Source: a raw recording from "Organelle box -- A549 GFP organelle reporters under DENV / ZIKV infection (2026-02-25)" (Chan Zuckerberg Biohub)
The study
Live A549 human lung adenocarcinoma cells, each well carrying one GFP-tagged organelle marker, were imaged in 3D every 6 h on a spinning-disk confocal in two uninfected replicate wells, one Dengue-virus well and one Zika-virus well. The collection allows organelle markers to be compared across these conditions.

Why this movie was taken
It is one uninfected field (well B1), one of 18 uninfected fields with this marker; there are 9 Dengue and 9 Zika fields. Left panel: GFP-tagged EDC4, a marker for P-bodies, as the archive's maximum projection, which may not span the full cell depth; shown with gamma 0.7 and fixed contrast, so the brightest parts can saturate. Right panel: label-free phase of the same field, one plane. 0.352 µm per pixel. Only 4 frames, at 0, 6, 12 and 18 h after the first frame; cells can move, divide or detach unseen between them. No virus was added here, and no channel reports infection. Bleaching, drift and focus were not corrected. Fields of one well may overlap and are not independent replicates. The field was not chosen for what it shows.

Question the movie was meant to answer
What do the EDC4 signal, cell shape and cell number look like over 18 h without virus, as a baseline for the infected wells?

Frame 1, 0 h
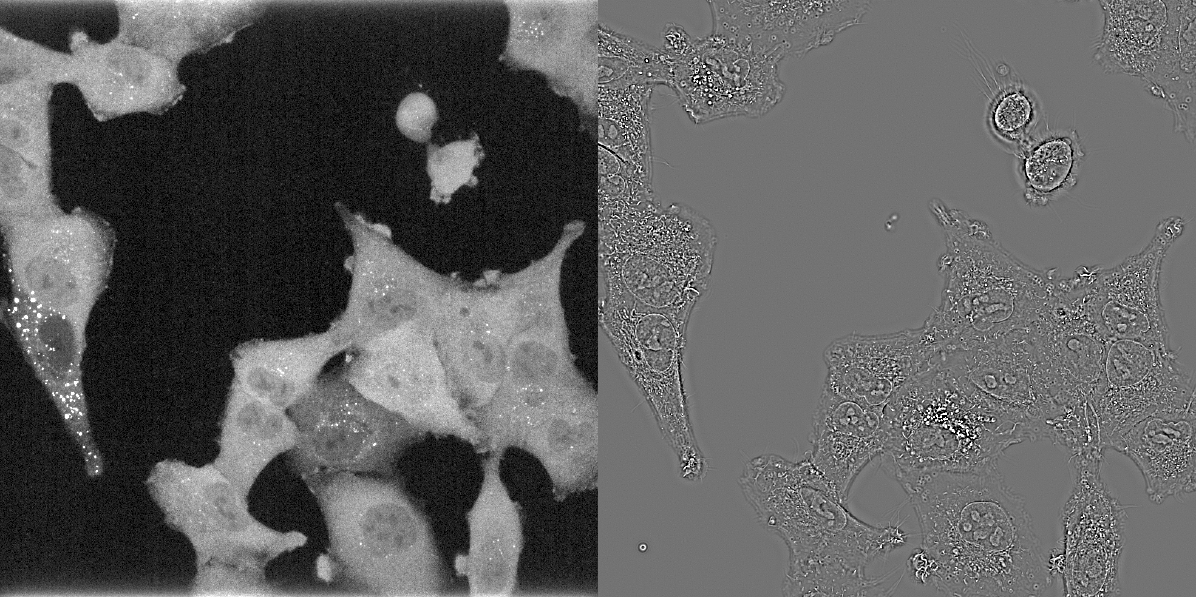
These A549 cells carry GFP on EDC4, a scaffold that brings the decapping enzyme DCP2 together with its activator DCP1. From other work, P-bodies are condensates of such decay factors with translationally repressed mRNA. They exchange protein with the cytosol and grow or dissolve as translation and stress change. Flaviviruses have been reported to disturb them, so these virus-free cells set the baseline for puncta, shape and number.

Most cells are spread in loose epithelial islands with open substrate around them, leaving room to migrate and divide. EDC4 is mostly diffuse in the cytoplasm and weaker in nuclei, with a few small puncta per cell, many near the nucleus, consistent with P-bodies in unstressed cells. Cells already differ. One tapered cell at the left edge holds dozens of large, bright foci, possibly enlarged P-bodies or aggregated reporter. A dim cell in the central island has many puncta around its nucleus, where phase shows a cluster of coarse granules; some of its signal could be vesicle autofluorescence.

Two neighbouring cells are rounded, one smooth and one ragged, with thin fibres extending from the smooth one in phase. They may be recent daughters, or cells that are loosening or dying; one time point cannot decide.

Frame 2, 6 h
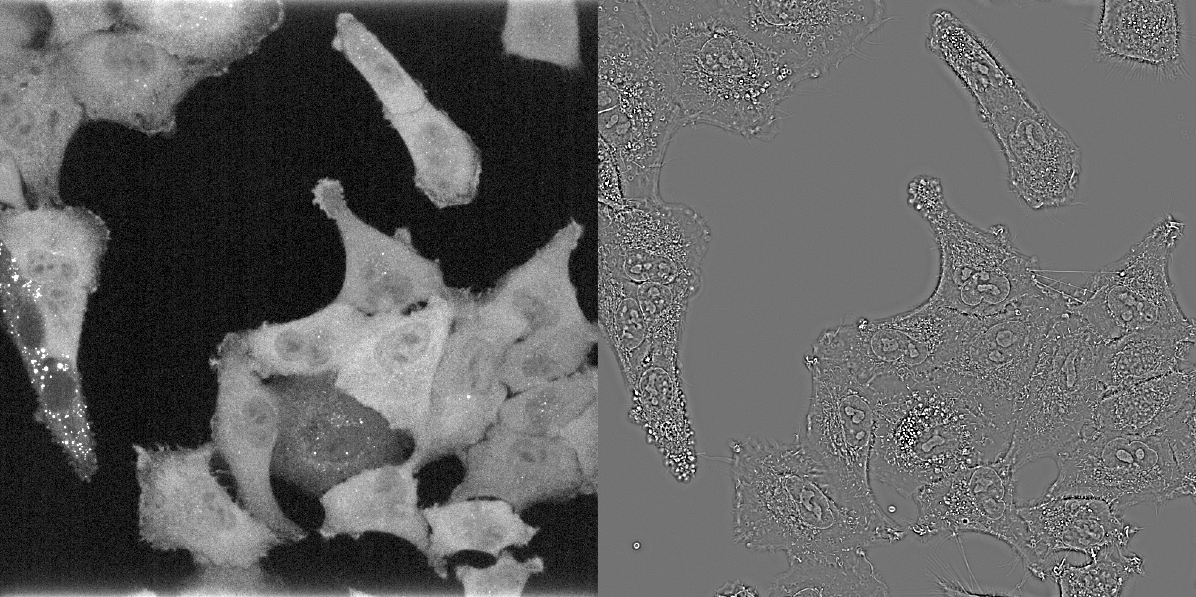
Ordinary P-bodies are becoming scarcer. Distinct puncta outside the focus-rich cells fall from about 7.7 to 4.9 per 1000 µm² of cell, while diffuse EDC4 drops only slightly. Such small dimming would remove few puncta, and those left are no blurrier. EDC4 has therefore probably moved from P-bodies to the cytosol as mRNA demand changed, though a focus loss hiding the smallest ones cannot be excluded.

The two rounded cells have flattened and lie end to end as a pair of elongated cells with clear nuclei, almost certainly the same two. Re-attachment and spreading argue against dying cells and fit daughters spreading after mitosis, though the division itself was not caught. The central island has rearranged, with several compact cells lining its lower edge where one large cell and a tapered neighbour sat. Migration, division or both could explain this.

The dim cell keeps its low signal, perinuclear puncta and coarse granules. Bright foci also persist at the left edge, so this is probably not a brief stress response. They now surround two EDC4-poor nuclei. Some foci already lay beyond the tapered cell at 0 h, so a second focus-rich cell moving in is as likely as division. Small blebs now cover the lower cell's tip, a sign of an active or strained cortex. The diffuse-EDC4 neighbour above, with one large nucleus before, now shows two smaller ones, suggesting it divided.

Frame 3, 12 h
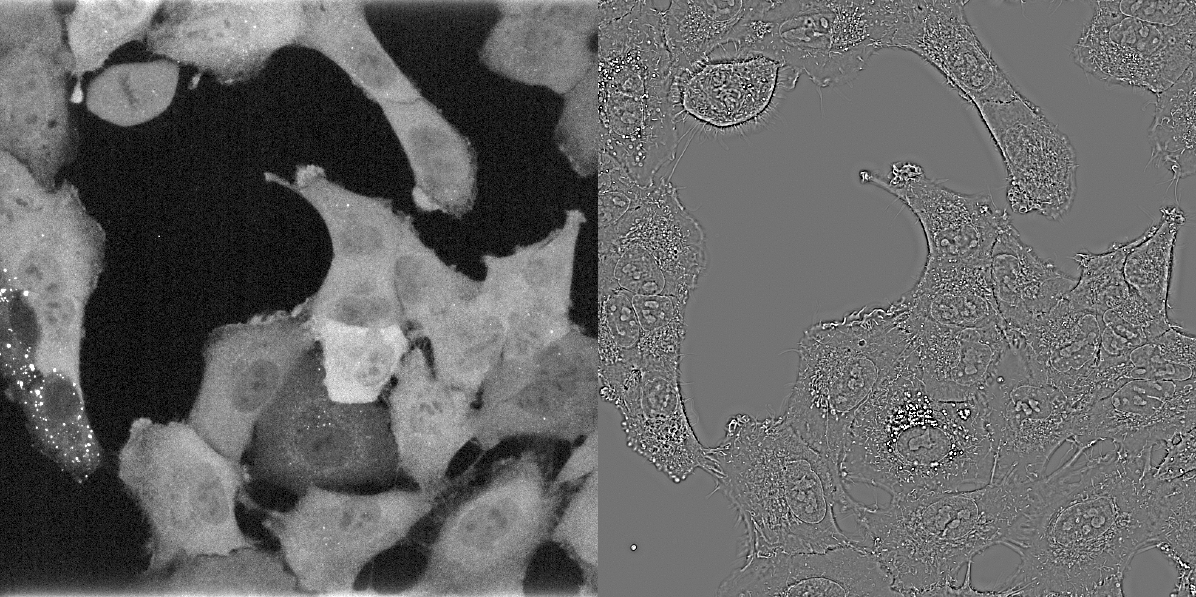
A cell beside the upper-left island has entered mitosis. It has rounded into a smooth oval, still tethered by fine retraction fibres, and an EDC4-poor bar about 15 µm long at its centre is probably the metaphase plate excluding the reporter. Its EDC4 is mostly diffuse, with one small focus left. In U2OS cells P-bodies disassemble as mitosis begins [PMC3534667], but sparse puncta are also normal in its interphase neighbours. In another uninfected well, two cells with a similar central bar still hold about six foci each, so clearance is not complete in this line.

Puncta have thinned again across the ordinary interphase cells, to about 3.5 per 1000 µm², while the focus-rich left-edge cells keep theirs, still around two nuclei. Their persistence argues against a general loss of detection and favours a long-lived state.

The islands are closing their gaps: the elongated pair now touches the upper island and nearly reaches the central one, while a broad cell occupies the lower edge. A compact, EDC4-bright cell borders or partly overlaps the dim cell; it may be the earlier bright neighbour contracted, or a daughter.

The dim cell shows about 8 clear puncta instead of about 20, although its coarse granules persist. Its puncta do not sit preferentially on those granules, which weakens vesicle autofluorescence as their source without excluding it; P-body turnover or focus could explain the loss.

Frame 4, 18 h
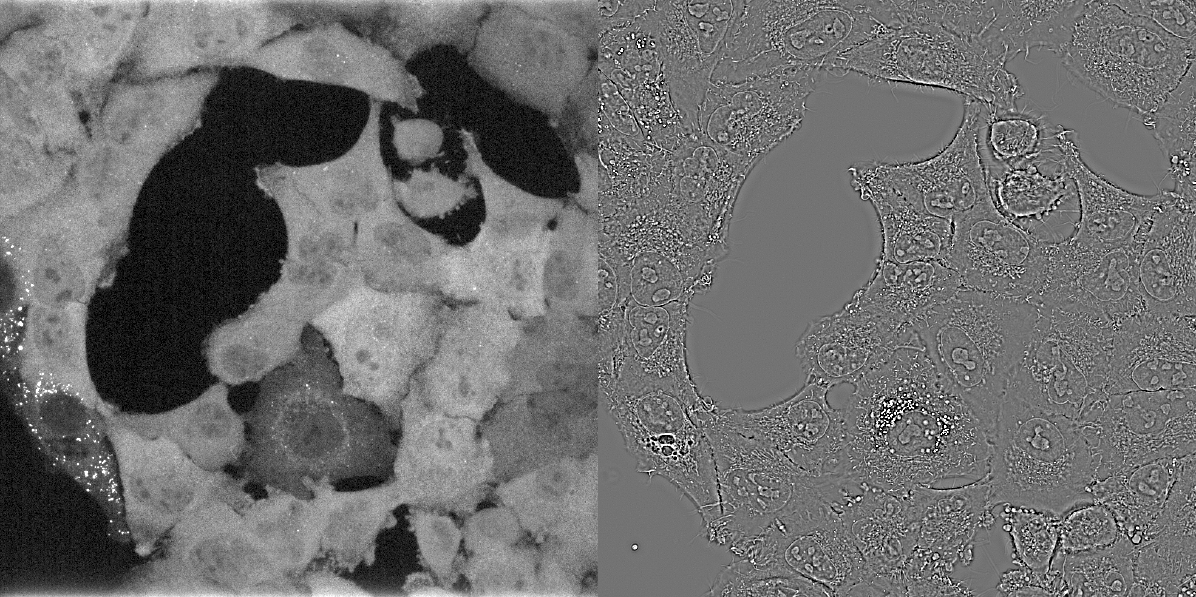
The uninfected cells keep growing toward confluence: the upper island has joined its neighbours on both sides, shrinking the large gap to an enclosed crescent, and cells now cover about three quarters of the field. The metaphase cell is gone and spread cells occupy its site, probably including its daughters, though the division was missed. Two rounded neighbours, one smooth and one ragged and both without clear EDC4 foci, lie close to where the lower elongated cell was. They may be its daughters; if the first rounded pair was also post-mitotic, that would be a short cycle, so one of these roundings may not be a division. Detachment remains possible. A second, partly rounded pair sits at the lower edge of the field.

The compact EDC4-bright cell is probably the broad, dimmer cell now beside the dim cell. Spreading and thinning could explain the drop without EDC4 loss.

Ordinary puncta have thinned further, to about 2.5 per 1000 µm², though diffuse EDC4 is unchanged since 12 h. This fits P-bodies dispersing as the culture crowds: in endothelial cells, sparse cultures also carry more EDC4 puncta per cell than dense ones [PMC8547432]. Density is only one possible cause. The dim cell's perinuclear puncta are distinct again, so their 12 h fading may have been focus or P-body turnover.

The focus-rich cells at the left edge keep their foci. Large EDC4-excluding, vacuole-like bodies now lie beside one nucleus, possibly stress or altered endolysosomes, showing that such abnormalities need no added virus.

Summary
EDC4 is a scaffold for mRNA decapping factors. It exchanges between a cytosolic pool and P-bodies, so puncta can form or dissolve as mRNA use changes. In these uninfected A549 cells, EDC4 remained mostly diffuse, and ordinary puncta became steadily scarcer as the cells crowded, from about 7.7 to 4.9, 3.5 and 2.5 per 1000 µm² of cell at 0, 6, 12 and 18 h. At 0 h the cells formed loose islands, and two rounded neighbours lay in open space. By 6 h that pair had almost certainly re-spread into two elongated cells. At 12 h one cell was rounded with a probable metaphase plate and a single small EDC4 focus, and the islands were converging. By 18 h the mitotic cell was gone, spread cells occupied its site, and the islands had joined around a remaining gap. Another rounded pair had appeared near the lower elongated cell's former site, and a partly rounded pair at the lower edge. Two unusual states lasted throughout: bright foci in cells at the left edge, and a dim central cell with coarse perinuclear granules. Migration and division together probably filled the field.

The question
The movie answers partly. Most cells show diffuse cytoplasmic EDC4, weaker nuclei and sparse puncta, with clear exceptions. Visible cells rise from about 23 to about 41, and their cover from 42% to 74% of the field. Area per cell stays near 800 µm², so the field fills with more cells rather than larger ones. The 12 h mitotic cell shows that division contributes, but cells crossing the field edge do too. Puncta per area fall about threefold. Three other uninfected fields, two from the other well, show a similar fall, so losing puncta over 18 h is part of the virus-free baseline and infected wells must be compared at matched times and densities. Diffuse signal falls only about 14% and puncta stay as sharp, so dimming alone does not explain it; small focus changes and incomplete depth could still contribute. The cause is not shown, and one field cannot show a virus effect.

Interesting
1. The left-edge cells keep large foci for 18 h, with diffuse EDC4 less than half that of a neighbour. A cluster of similar cells persists in another field of the same well. EDC4 may be drawn into a condensed or aggregated state, or expression may be low. Persistence and dim cytoplasm are clear; cause and identity are uncertain. Test with DCP1A and DDX6 staining, total EDC4 by antibody, and FRAP; add a lysosome marker for the 18 h vacuoles.

2. The dim cell keeps low EDC4 and coarse perinuclear granules at every time. It may express less reporter, or be stressed or senescent. After 0 h its puncta do not follow the granules, and a dim cell in the other well has perinuclear puncta without such coarse granules, so autofluorescence is less likely but not excluded. Low reporter may also make real P-bodies easier to see. Test with untagged cells, antibody to EDC4, and lysosome, lipid and senescence markers.

3. Ordinary P-bodies decline as cells crowd, while foci in the focus-rich cells do not. Density, medium ageing or recovery from handling before imaging could drive this. Confidence in the decline is moderate, in its cause low. Test by plating at several densities with and without fresh medium.

4. The 12 h mitotic cell keeps one small focus, whereas some mitotic-looking cells in the other well keep about six. P-body clearance in mitosis may be partial here. Confidence is low, with few cells. Test with 5-minute full-depth imaging and a DNA label.

